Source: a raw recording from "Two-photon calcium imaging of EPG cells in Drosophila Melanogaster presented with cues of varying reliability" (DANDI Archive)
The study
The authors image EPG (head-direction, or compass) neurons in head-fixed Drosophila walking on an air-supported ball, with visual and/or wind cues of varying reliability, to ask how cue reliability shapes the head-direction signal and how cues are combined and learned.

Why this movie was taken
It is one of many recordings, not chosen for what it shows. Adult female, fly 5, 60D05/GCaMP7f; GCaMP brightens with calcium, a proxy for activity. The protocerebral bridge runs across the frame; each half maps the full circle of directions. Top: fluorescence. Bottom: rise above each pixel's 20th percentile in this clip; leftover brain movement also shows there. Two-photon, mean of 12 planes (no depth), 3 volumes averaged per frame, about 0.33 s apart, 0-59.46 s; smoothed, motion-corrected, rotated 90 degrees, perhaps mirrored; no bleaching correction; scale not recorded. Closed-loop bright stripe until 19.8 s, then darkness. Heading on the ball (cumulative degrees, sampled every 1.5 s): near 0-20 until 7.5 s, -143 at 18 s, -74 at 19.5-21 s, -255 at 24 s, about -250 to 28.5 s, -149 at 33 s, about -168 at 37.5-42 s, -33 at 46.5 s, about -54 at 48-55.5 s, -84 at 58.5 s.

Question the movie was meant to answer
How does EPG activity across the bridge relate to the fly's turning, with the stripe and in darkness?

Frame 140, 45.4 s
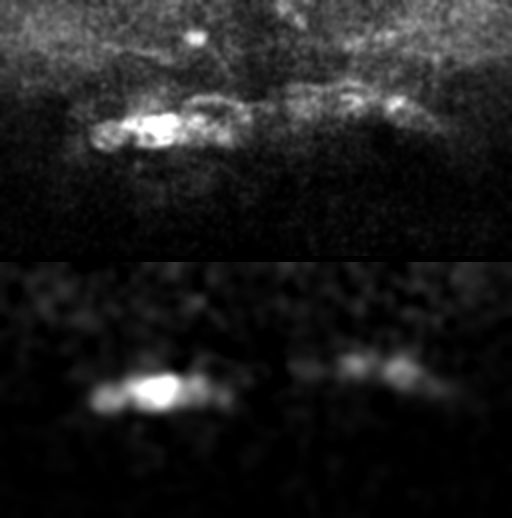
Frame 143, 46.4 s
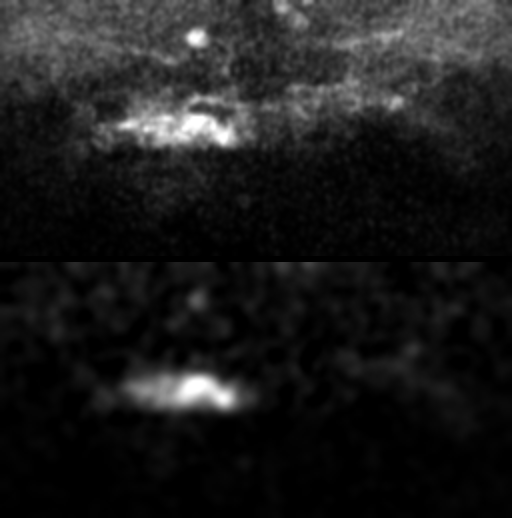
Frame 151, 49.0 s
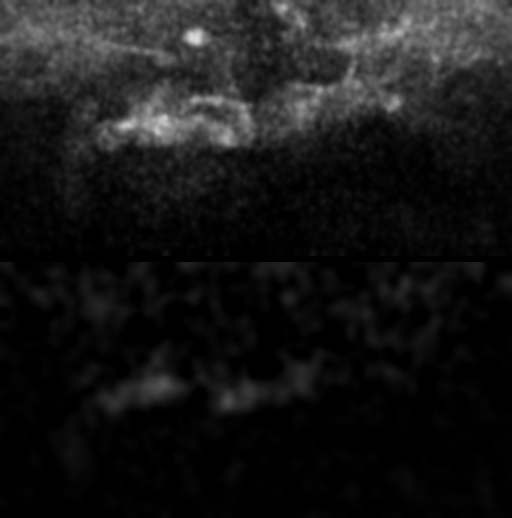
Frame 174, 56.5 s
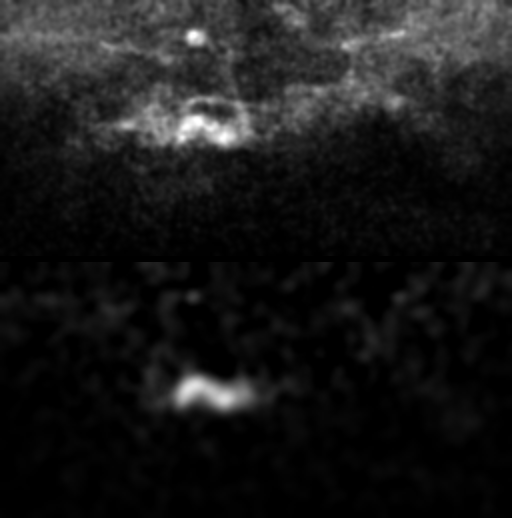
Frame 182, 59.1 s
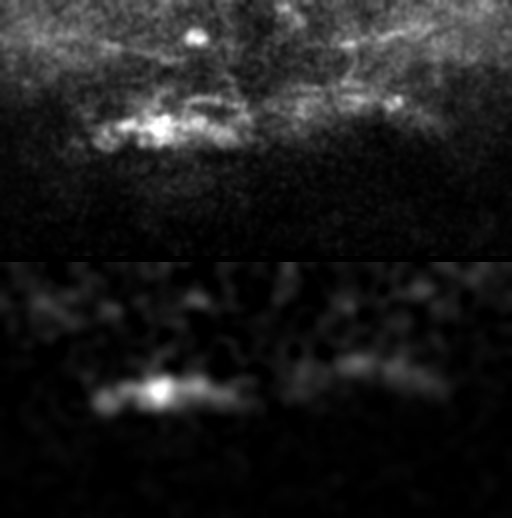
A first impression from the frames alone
A wrong heading estimate appears to survive several seconds of EPG silence. Frames: the bump weakens from 47.4 s, is near baseline through about 50-54 s, and is bright again in the medial glomeruli by 55.9-56.5 s, close to its place before the fade. Heading record: the offset is more than 100 degrees both before and after. This separates stored memory from a reset to true heading, which the 38.6-42.8 s fade could not do because the bump was then correct. Inference: the network stored its own estimate, error included. A default preferred site is the main rival explanation, since both fades end in medial glomeruli.

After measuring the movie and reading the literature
A fly's dimmed compass returns with its error
In one fly that stopped turning in the dark, the compass signal faded almost to nothing for about five seconds and then brightened near where it had been, still over 100 degrees from where its recorded turns predict; published work already says such fades typically end in the same place.

The test this claim needs could not be run: fades starting at well-separated places in darkness, to tell a stored estimate from a preferred site. What follows is one event in one fly.

Compass (EPG) neurons carry one bump of activity per half of the bridge, and its place is the fly's heading estimate. I straightened the bridge and measured the bump frame by frame. From 48 to 55.5 s the fly did not turn, and the mean rise fell from 33 to about 10 units while background hardly changed. The bump came back at 255 deg, having been at 226-239. Its offset from heading was 73 deg with the stripe and 60 in early darkness, but -175 just before the fade and -169 after it: an error of 110-130 deg, kept. The error arose at about 45.4-47 s, when the bump moved against the recorded turn.

Silence is overstated. Bridge glomeruli stayed brighter than when the bump was elsewhere, and template fits find 13-20% of a bump at 210-270 deg. The fits are moderate. The lower panel subtracts each pixel's 20th percentile, which hides such a residue.

Measurements against memory: the three fades in this fly end at 256, 210 and 246 deg, within one region; in darkness the bump was never read at 0-120 deg although heading predicted 33 frames at 90-120; a stricter threshold widens the return error to 39 deg; and of three non-turning epochs wholly in darkness in other flies, only one ended within 25 deg of its start, the others shifting 41 and 46. Measurements for it: all 3 fades here returned within 36 deg at the 40% threshold, and 3 fades in other flies within 37, though only one of those was in darkness; a dimmed bump stayed near 312 deg at 24.5-27.8 s. Return to true heading is contradicted for this event. The whole event appears in 0 of 5 other movies.

Seen: fade, return, preserved error, weak residue. Untested: immobility (only turning is recorded), cause, and what holds the estimate.

I found nothing on this in the passages of the source paper that I read; it excludes immobile moments and poor fits from key measures. PMC5306390 already says that the bump sometimes fades when the fly is stationary for long, typically reappears in the same location, and may be stored below threshold. Drift in darkness is known. Keeping an error when there is no cue and no turn follows from the two (inference).

Verdict: the observation is confirmed; the stored-estimate reading is likely but not separated from a preferred site; the phenomenon is known.

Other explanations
1. Preferred site or region in this fly (about 20%). The test the claim needs, fades from well-separated sites, cannot be run here. For: the three fades end at 256, 210 and 246 deg after starting at 278, 245 and 231; in darkness the bump was never read at 0-120 or 330-360 deg, while recorded heading predicted 33 frames at 90-120; and it jumped to this region against the turn. Against: the dimmed bump stayed near 312 deg at 24.5-27.8 s, and within flies 6 and 13 dimmed bumps kept different sites, mostly with a cue on.
2. Reset to true heading: contradicted for this one event (predicted place over 100 deg away). It relies on heading sampled every 1.5 s and on path integration being the truth.
3. Focus, movement, bleaching: unlikely.
4. Error in the ball record rather than the bump (about 5%): brief turns between samples are unseen.
5. Memory without any activity: not testable; a residue makes it unnecessary.

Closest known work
PMC5306390 (opened), summarising Seelig and Jayaraman 2015: when the fly was stationary for a long time the bump would sometimes fade but typically reappeared in the same location when it moved again; it suggests storage other than calcium, such as subthreshold voltage. Same: fade, return in place, hidden storage. What is left as new: only that the returning estimate was already wrong by over 100 deg, and a rough measure of residue, in one event.
PMC4704792 (the primary source): tried, not openly available.
PMC5440168 (opened by keyword): E-PG phase follows turns in darkness with drift and larger slow shifts; model amplitude depends on velocity input. No fade and return in the passages read.
PMC5529380 (opened by keyword): persistent-bump model; no fade in passages read.
PMC10881393 (opened by keyword): nothing on fades in passages read.

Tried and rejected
Background or focus change: rejected. Complete silence: not supported; residue of 13-20% under three baselines, but fits are moderate. Template fits to held-out bright windows (46.3-47.8 and 55.8-57 s) recover 210 and 240 deg with R2 0.97-0.99; the 6.2-8.2 and 24.5-27.8 s checks in a check lie within the template frames and so are not independent. Heading lag: rejected. Raw vector phase of the residue: too weak to read. My first '6 of 9 epochs' as evidence for memory: weakened, since most had a cue. Projection and display: averaging 12 planes or 3 volumes (0.33 s) cannot make a fade of 5 s or a shift of 110 deg, but subtracting each pixel's 20th percentile within the clip makes the lower panel look emptier than it is and helped to suggest silence. The 60 s excerpt leaves only 19.8 s of stripe as the offset reference.

